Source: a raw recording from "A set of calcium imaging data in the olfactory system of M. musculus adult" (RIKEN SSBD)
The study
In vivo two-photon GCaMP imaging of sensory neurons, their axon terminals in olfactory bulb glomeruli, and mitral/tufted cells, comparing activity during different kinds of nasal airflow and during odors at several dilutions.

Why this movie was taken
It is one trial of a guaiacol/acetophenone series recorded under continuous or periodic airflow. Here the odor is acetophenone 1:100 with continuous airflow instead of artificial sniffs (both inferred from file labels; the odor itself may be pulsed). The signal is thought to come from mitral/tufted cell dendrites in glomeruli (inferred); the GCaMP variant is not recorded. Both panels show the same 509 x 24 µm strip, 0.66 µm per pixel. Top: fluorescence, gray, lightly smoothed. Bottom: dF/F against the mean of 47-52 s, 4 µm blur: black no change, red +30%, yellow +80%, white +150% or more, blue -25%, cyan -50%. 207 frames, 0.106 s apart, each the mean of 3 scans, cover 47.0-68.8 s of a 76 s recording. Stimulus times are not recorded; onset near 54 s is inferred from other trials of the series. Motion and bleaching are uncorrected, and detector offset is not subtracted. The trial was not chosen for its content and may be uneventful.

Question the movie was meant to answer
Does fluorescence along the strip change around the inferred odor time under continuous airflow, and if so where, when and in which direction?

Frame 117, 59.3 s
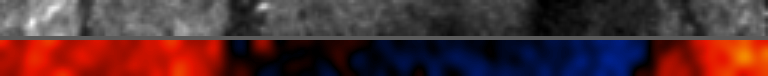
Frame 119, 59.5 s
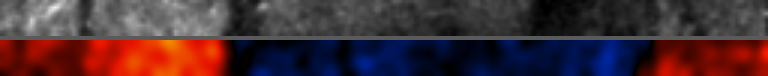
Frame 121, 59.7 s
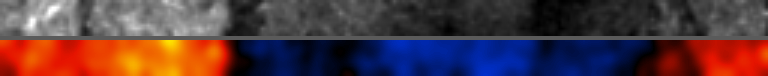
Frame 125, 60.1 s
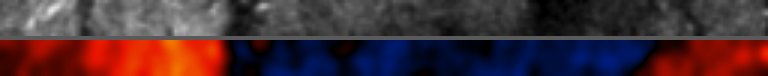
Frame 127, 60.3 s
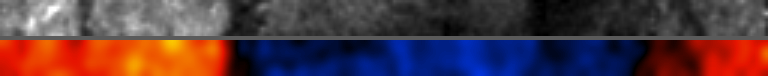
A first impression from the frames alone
The middle glomerulus may be tonically driven and cut back by a dip after each pulse. Seen: late in the train this glomerulus peaks at about 47-50% (59.7, 60.3 s), falls to about 24-26% within 0.2 s, and climbs back before the next pulse. After the last dip it reaches about 44% at 60.8 s and holds about 45% until 61.1 s, although no pulse comes. The missing pulse works as a natural test: without it, both the extra burst and the dip vanish and the signal stays near the usual peak. Inference: the beat here may be a sustained receptor or recurrent drive interrupted by pulse-triggered feedback inhibition, rather than a series of separate excitations as in the near-end and last glomeruli. If so, neighbours with the same 0.6 s period carry opposite kinds of modulation. Slow odor clearance or recurrent excitation could also sustain the plateau.

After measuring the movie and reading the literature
Delayed second rise after each odor pulse
In two of two comparable recordings from one spot in the mouse smell center, each odor puff gave a quick signal, a short dip and a second rise that lingered after the last puff; whether the dip is active inhibition is untested.

The tests that would settle the first reader's mechanism, imaging the receptor axon terminals, blocking inhibition, and omitting a pulse in mid-train, cannot be run on these files. The nearest substitute, the end of the train, is clear in one trial and weak in the other.

The pattern itself is real. During ten acetophenone pulses in continuous airflow, the glomerulus between the two gaps bursts with each pulse, dips about 0.2 s later and climbs again. The dip is present in 20 of 20 cycles in two trials and the recovery in 19 of 20, across the whole width of the glomerulus. After the last pulse it reaches 46% and stays near 45% until 61.07 s, when the near-end and far-end glomeruli are silent. Clipping, repeated frames and in-plane motion do not explain it; averaging three scans per frame blurs the dip but would not make it.

The hold is short. An eleventh peak was due at 60.98 s, and the signal is below dip level 0.30 s later, or 0.55 s in trial 73. This is a lingering response, not a steady drive.

Nor must the dip be suppression. If each pulse evokes a burst and a later, slower excitation, their sum gives nearly the same waveform: excitatory-only fits reach R2 0.95 and 0.94, free fits 0.97 and 0.94, and the same test does find suppression in a neighbour. Against this, the excitatory fit misses the main movie's plateau by 14 points in one frame, and the omitted-pulse signal there is 12 points above every one of five earlier cycles at 0.1 s. In trial 73 the excess over all five is at most 2 points with the fitted clock, and across the dip window the mean excess is 2.1, against 6.4 in the main movie; both change when the clock is shifted by half a frame.

The late rise depends on odor. In two guaiacol trials the same glomerulus responds more strongly but shows one peak in the cycles examined and falls at once after the last pulse; this comes from the gray panel, as the color panel clips. A slow indicator is therefore unlikely. Slow or interrupted receptor firing, recurrent excitation, and mitral after tufted output all remain possible, and dendritic signals cannot separate them.

Biphasic and tonic glomerular input and hyperpolarization after inhalation are published. The presumed source, Iwata et al. 2017, could not be opened. What remains is one odor-dependent example in one glomerulus, in two trials.

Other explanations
(1) First reader: sustained drive cut by pulse-triggered feedback inhibition, about 22%. For, main movie: omitted minus mean of cycles 6-10 is +14 points at 0.1 s, +11 at 0.15 s. Against: +2 at 0.2 s and -6 at 0.25 s; in trial 73 only +4, +7, +5, -2, and over all five phases +2.1 (main +6.4); shifting the clock by 0.05 s moves the averages to 1.8-8.2 in the main movie and -0.2 to 2.1 in trial 73. The response also falls to dip level within one period. (2) Peripheral cause: receptor neurons silenced at the 1:100 peak and resuming, or odor lingering, about 18%. Fits odor dependence and a dip from pulse 1; untested. (3) Lateral inhibition as in G4: G4's trough falls about at the G2 burst, not the dip, so no shared simple time course; a delayed lateral effect remains possible within (1). (4) Stray light from G1 adding the burst to a late-phase glomerulus, about 5%: burst modulation in G2 exceeds G1's and spans its width; a G1+G6 mix explains R2 0.66 and 0.57. (5) In-plane motion, clipping, repeated frames: not supported; z motion not testable.

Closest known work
Nearest, opened in part: PMC7378796, putative tufted cells are hyperpolarized just after inhalation, constraining spike timing. Same: pulse-locked interruption of an excitatory response. Differs: single cells, natural sniffing, no missing pulse. PMC8059884 (passages): glutamate input to glomeruli is phasic, tonic or biphasic by odor, and suppressive calcium responses nearly always follow reduced glutamate; supports an input explanation; biphasic there is mostly slower. PMC6597857 (passages): inhalation-linked suppression rare at slow inhalation. PMC8578712 (passages): glutamate-receptor block enhanced tonic-type drive. PMC12236928 (passages): early glomeruli suppress later mitral/tufted responses for over 180 ms. PMC6030445 (passages): mitral and tufted cells lock to opposite sniff phases. PMC5179112 (one passage): excitation then inhibition per breath. PMC8127944: title and abstract opening only. Left as new: only the odor-dependent burst-dip-late rise in one glomerulus, with the end of the train as a weak omitted-pulse test.

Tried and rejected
Guaiacol counts and kernel fits from the color panel are withdrawn because that panel clips; my first report's R2 values for them were not used as evidence. The automatic recovery count gives 6 of 10 in guaiacol 77 and 2 of 10 in 79, but the gray traces printed for the last cycles show one broad peak and no second peak, so those counts reflect the later response falling in a fixed window. In periodic trial 75 the fixed windows give 6 of 10 and 7 of 10 against an air-driven baseline SD of 6.1%; not used for the claim. Gray dF/F is about twice the color value because of the display black point. A G1+G6 mix fails; adding G4 with negative weight gives R2 0.84-0.85 but says only that G4 is low when G2 is high. Periodic phase fits: beat 8.2% before odor, 7.0% after, with moving phase over about three cycles; not used. No separate early and late regions were found inside G2.

